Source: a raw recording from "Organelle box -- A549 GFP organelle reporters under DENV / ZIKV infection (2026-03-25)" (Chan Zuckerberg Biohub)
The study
Live A549 human lung adenocarcinoma cells, each well carrying one GFP-tagged organelle marker, were imaged in 3D every 6 h on a spinning-disk confocal, in two uninfected control wells, a dengue-virus well and a Zika-virus well.

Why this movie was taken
It is one of 9 fields from the dengue well (C5) with GFP-tagged G3BP1, a marker for stress granules, collected for comparison with Zika (D5) and uninfected (A5, B5) fields. It was not chosen for what it shows and may be uneventful. Left: GFP-G3BP1, maximum projection, which may miss part of the cells' depth; gamma 0.7, fixed contrast, brightest parts may saturate. Right: label-free phase, one plane. Scale 0.353 µm per pixel. Only 4 frames, at 0, 6, 12 and 18 h after the first; filming began a few hours after virus was added, exact delay and dose not given. No channel reports which cells are infected. Cells can move, divide or detach unseen between frames. Bleaching, drift and focus are uncorrected. Fields of one well may overlap and are not independent replicates.

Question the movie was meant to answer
In a well given dengue virus, does the distribution or brightness of GFP-G3BP1, or the cells' number and shape, change over 18 h, and in which cells?

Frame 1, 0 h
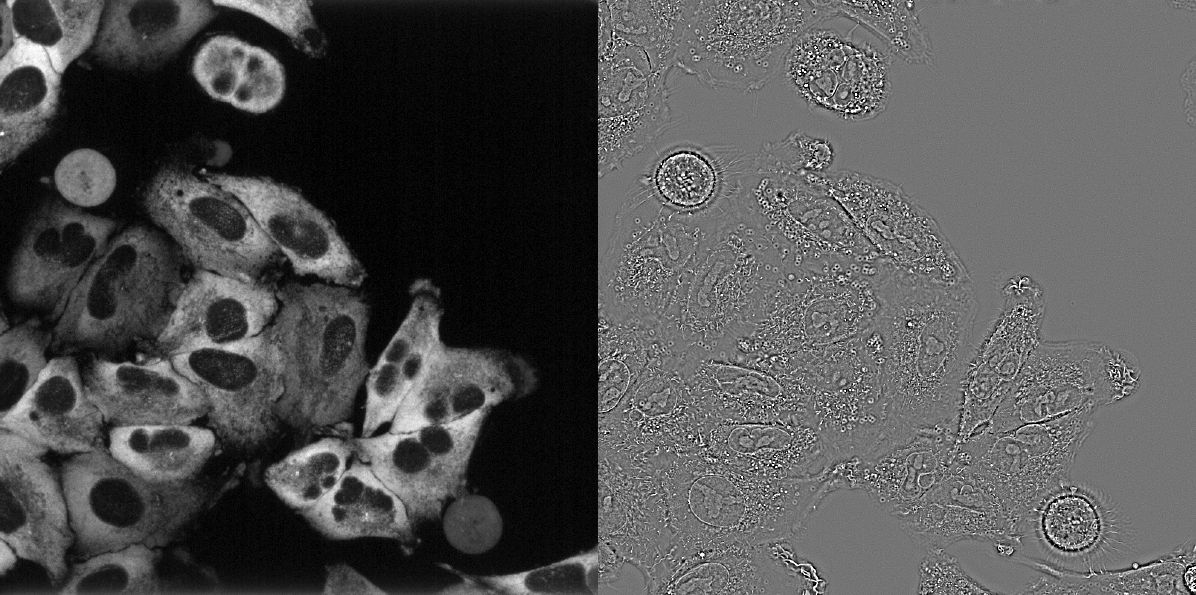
These A549 lung epithelial cells carry GFP-G3BP1, an RNA-binding protein that normally stays dispersed in the cytoplasm. When stress kinases phosphorylate eIF2α and translation initiation stalls, mRNA released from ribosomes lets G3BP1 condense with it into stress granules, seen as bright cytoplasmic puncta. Dengue replicates its RNA on ER membranes and could trigger this through the double-stranded-RNA sensor PKR, but in other studies flaviviruses often suppress granule assembly (PMC5225315), and dengue RNA binds G3BP1 itself (PMC4081823). The experiment asks which outcome prevails, and whether the cells survive.

A few hours after virus was added, the cells show no widespread stress-granule response: G3BP1 fills the cytoplasm smoothly and is largely excluded from nuclei, with only rare small bright specks. Brightness differs between neighbours, probably reflecting reporter expression and cell thickness. The flat cells remain attached in a patch beside open substrate. Two spherical cells have G3BP1 throughout and no dark nucleus; phase shows fine retraction fibres around them, so they are probably in mitosis with the nuclear envelope dissolved. Several other cells have lobed or multiple nuclei, suggesting earlier faulty divisions. The rounded body above the patch is probably a tightly joined pair of recent daughters, since a border runs between its two halves and each half holds separate nuclear pieces. Nothing here identifies infected cells, so none of these features can yet be attributed to dengue.

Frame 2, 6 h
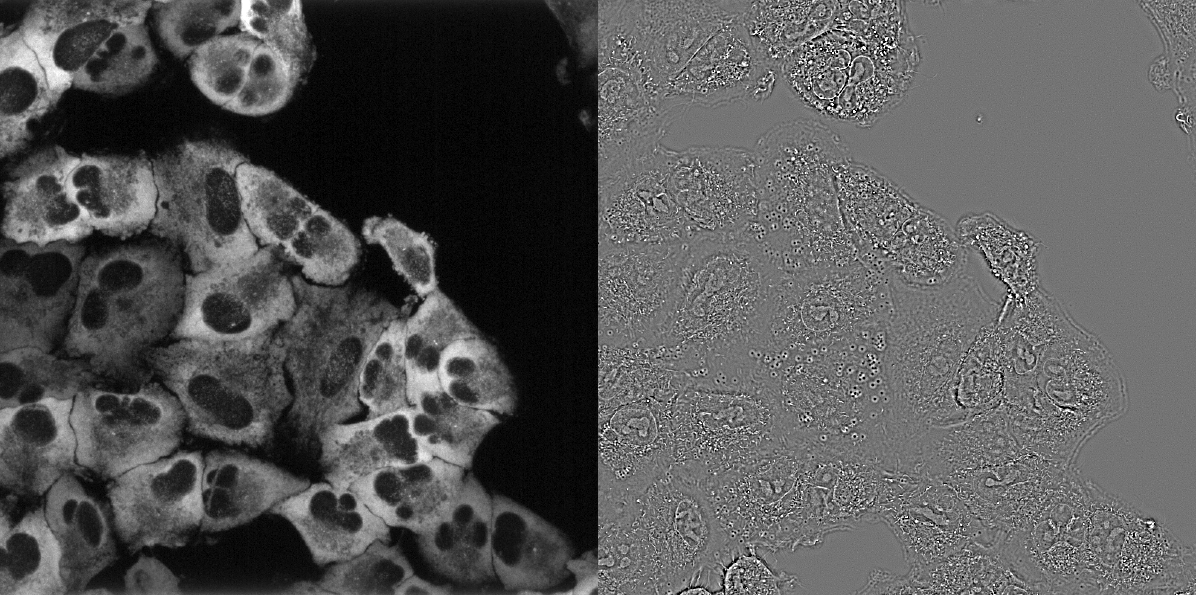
The population is still proliferating, with no visible stress-granule response. G3BP1 remains dispersed through the cytoplasm and outside the nuclei, with only occasional specks, so any infected cells here have not condensed it into abundant granules at either time point.

Both spherical cells are gone, and a pair of flat cells with G3BP1-excluding nuclei lies near each former position. They are probably daughters that finished mitosis and respread, which supports the earlier reading. An edge cell that had one oval nucleus also seems to have become an adjoining pair. Several presumed daughters have lobed or fragmented nuclei, suggesting that chromosome segregation or nuclear reassembly is still going wrong, with or without dengue.

The upper doublet stays rounded and joined, each half still with more than one nuclear piece, while a small, ragged cell of uncertain origin clings to the patch edge. In phase, round vesicles are more conspicuous in two central flat cells; they could be lipid droplets or endosomes, but focus may contribute.

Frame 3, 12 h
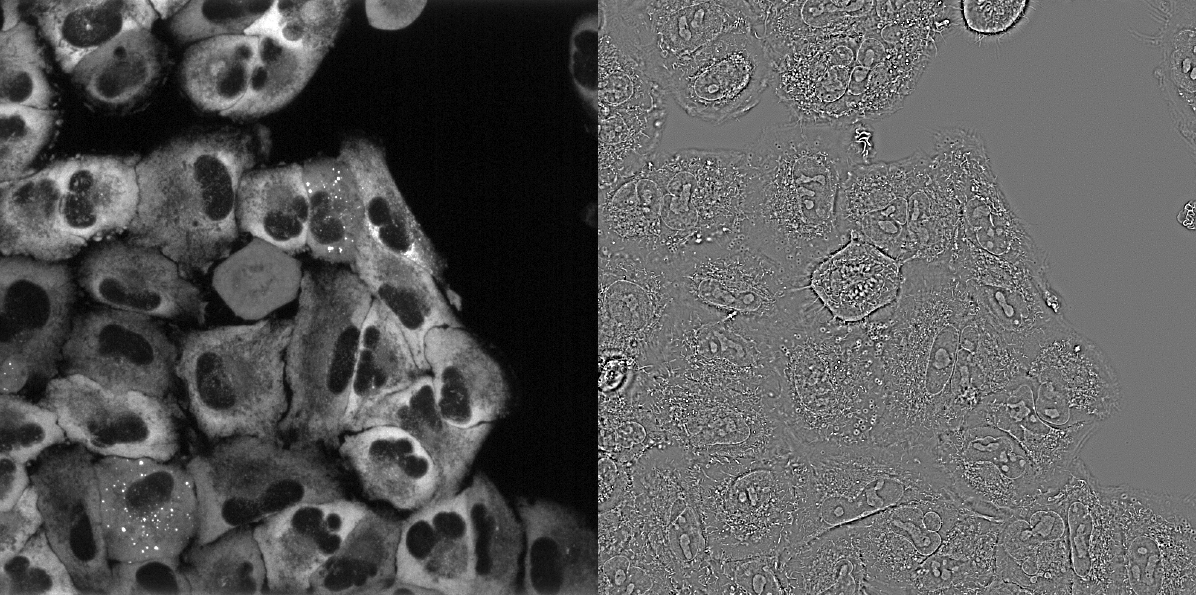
G3BP1 has now condensed in a few individual cells while most keep it dispersed. Bright, round puncta, roughly 1 µm across, are scattered through the cytoplasm of one cell near the upper free edge and one low in the patch, over an even background. Their dispersed G3BP1 is not unusually dim: the edge cell is somewhat dimmer than its partner, but the lower one is brighter than one flanking neighbour and dimmer than the other. A rounded cell at the left margin also holds a few puncta; it could be dividing or detaching. The edge cell appears to belong to the lobed-nucleus pair seen at 6 h, yet its adjoining partner lacks puncta, so the trigger acts cell by cell. Dengue double-stranded RNA activating PKR could explain this; in A549 cells given dengue virus 4, eIF2α phosphorylation came only after 12 h of infection (PMC10653888). Dengue also often activates RNase L in A549 cells (PMC8177694), which in wild-type A549 cells given double-stranded RNA yields small, round G3BP1 bodies instead of stress granules (PMC7008361). This marker alone cannot separate the two, nor prove infection. A third flat cell, possibly the ragged one now respread, has irregular bright accumulations beside its nucleus, less like granules.

Division continues: a central polygonal cell and one at the upper margin have G3BP1 throughout without nuclear exclusion, and retraction fibres surround the central one, so both are probably mitotic.

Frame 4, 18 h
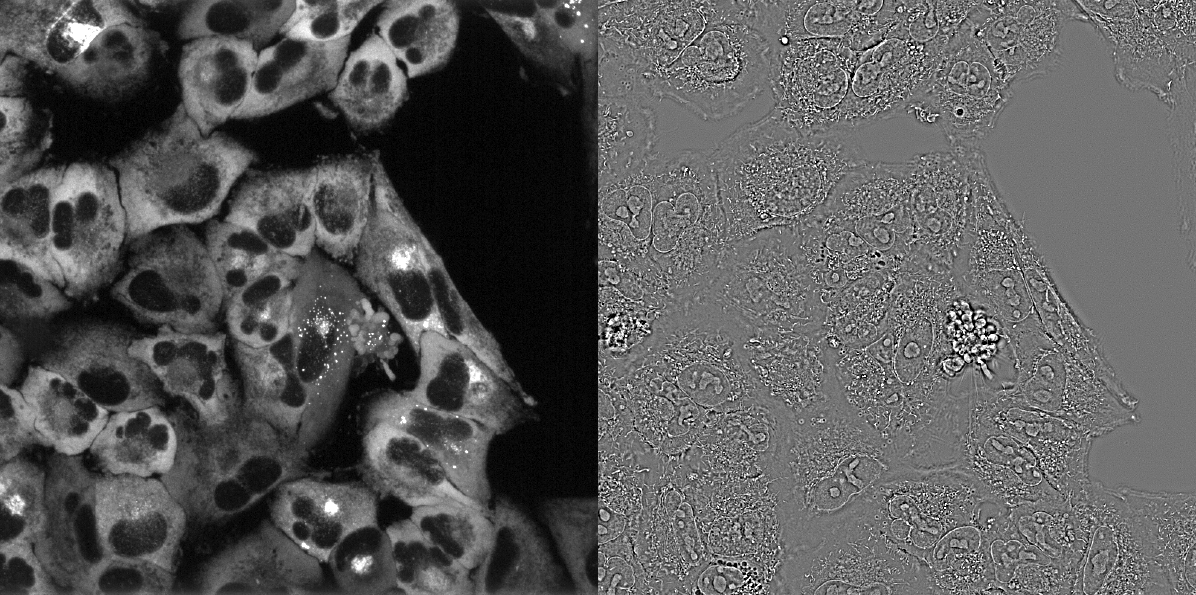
G3BP1 condensation has spread to more cells, takes two forms, and has probably reversed where it began. Many round puncta surround the nucleus of a large central cell, probably one with dispersed G3BP1 at 12 h; its dispersed pool was already dim then and has not clearly fallen. A cell low on the free edge and one at the upper right have puncta too. Several others carry one dense, irregular juxtanuclear cluster instead, including a cell on the free edge, probably the one with accumulations at 12 h or its neighbour, and a strongly expressing cell at the upper left. Dengue replicates on perinuclear ER and its RNA colocalizes with G3BP1 in other cells (PMC4081823), so G3BP1 might be gathering with viral RNA there, but an aggregate near the centrosome is equally possible.

Both 12 h punctate sites now hold attached cells without abundant round puncta. The lower one sits between the same neighbours and its dispersed G3BP1 is roughly 40-50% brighter, so its puncta probably dissolved; at the edge, a cell still adjoins the same lobed partner. Dengue-infected liver cells are reported to form a few granules that come and go (PMC5225315), but replacement between frames cannot be excluded.

A shrunken cell beside the large punctate one is blebbing extensively and contains puncta, consistent with apoptosis, although dividing cells can also bleb. Its origin is unclear.

The central mitotic cell has probably produced the adjoining pair nearby, each with several nuclear fragments and a patchy G3BP1 accumulation between them. Most cells remain attached with dispersed G3BP1.

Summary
G3BP1 normally stays dispersed in the cytoplasm and condenses with untranslated mRNA when translation initiation stalls. Dengue RNA could trigger this through PKR, although flaviviruses often suppress it. At 0 and 6 h, these A549 cells kept G3BP1 diffuse and outside their nuclei, with only rare specks. Two rounded, probably mitotic cells at 0 h were replaced by likely daughter pairs at 6 h. At 12 h, two separated flat cells contained many round puncta while adjoining cells did not; a rounded cell at the margin had a few, and another flat cell had irregular accumulations beside its nucleus. By 18 h, both flat punctate sites held attached cells without abundant round puncta, and at the lower site the same cell had probably dissolved them. Meanwhile a large central cell and a few others had gained puncta, and several more carried a dense juxtanuclear cluster. A shrunken, blebbing cell containing puncta was probably apoptotic. Division continued, with many multilobed or fragmented nuclei throughout. Most cells stayed attached with dispersed G3BP1, so condensation was a late, probably reversible response of a minority.

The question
The movie answers this partly. G3BP1 distribution changes clearly: it is diffuse at 0 and 6 h, punctate in a few cells at 12 h, and punctate or clustered in a larger minority at 18 h. Population brightness does not change: median signal over cell-covered area stays level. That area grows from about 46% to 65% of the field through division, spreading and probably movement, as it also grows in uninfected fields; most cells keep their shape, while one punctate cell blebs at 18 h. Three uninfected fields show only small specks, without cells full of round puncta or large clusters, whereas another dengue field gains both by 12–18 h and a Zika field gains puncta by 6 h and clusters by 12 h. This favours an effect of virus, but wells are few and the movie cannot show which cells are infected or whether the condensates are stress granules. That needs an infection marker and granule-specific stains.

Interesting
1. Puncta and single juxtanuclear clusters look like different assemblies (12 and 18 h). Puncta could be stress granules or RNase L-dependent bodies; wild-type A549 cells given double-stranded RNA make the latter (PMC7008361), and the puncta here are small and round. Clusters could be viral replication sites or aggresomes. The difference is clear, the identities uncertain. Staining for dsRNA, NS3, eIF3, poly(A) RNA and vimentin, with PKR or RNase L knockout, would separate them.

2. Puncta are probably transient. At 18 h the lower 12 h site has the same neighbours, no abundant round puncta and a dispersed signal roughly 40–50% brighter, as if condensed G3BP1 had been released; cell thickness could contribute. Depletion is not general: the large central cell was already dim before its puncta appeared and did not clearly dim further. I am moderately confident of dissolution there, less so at the edge site. Imaging every few minutes with total GFP through cell depth and puromycin labelling would test whether granules cycle with translation or precede death.

3. Multilobed and fragmented nuclei are common from 0 h, recur in presumed daughters, and are also common in the uninfected fields. This suggests chronic segregation or nuclear-assembly errors in this reporter line that do not require virus; the cause is unknown. Comparing untagged parental cells and filming labelled chromatin would separate reporter and clone contributions.

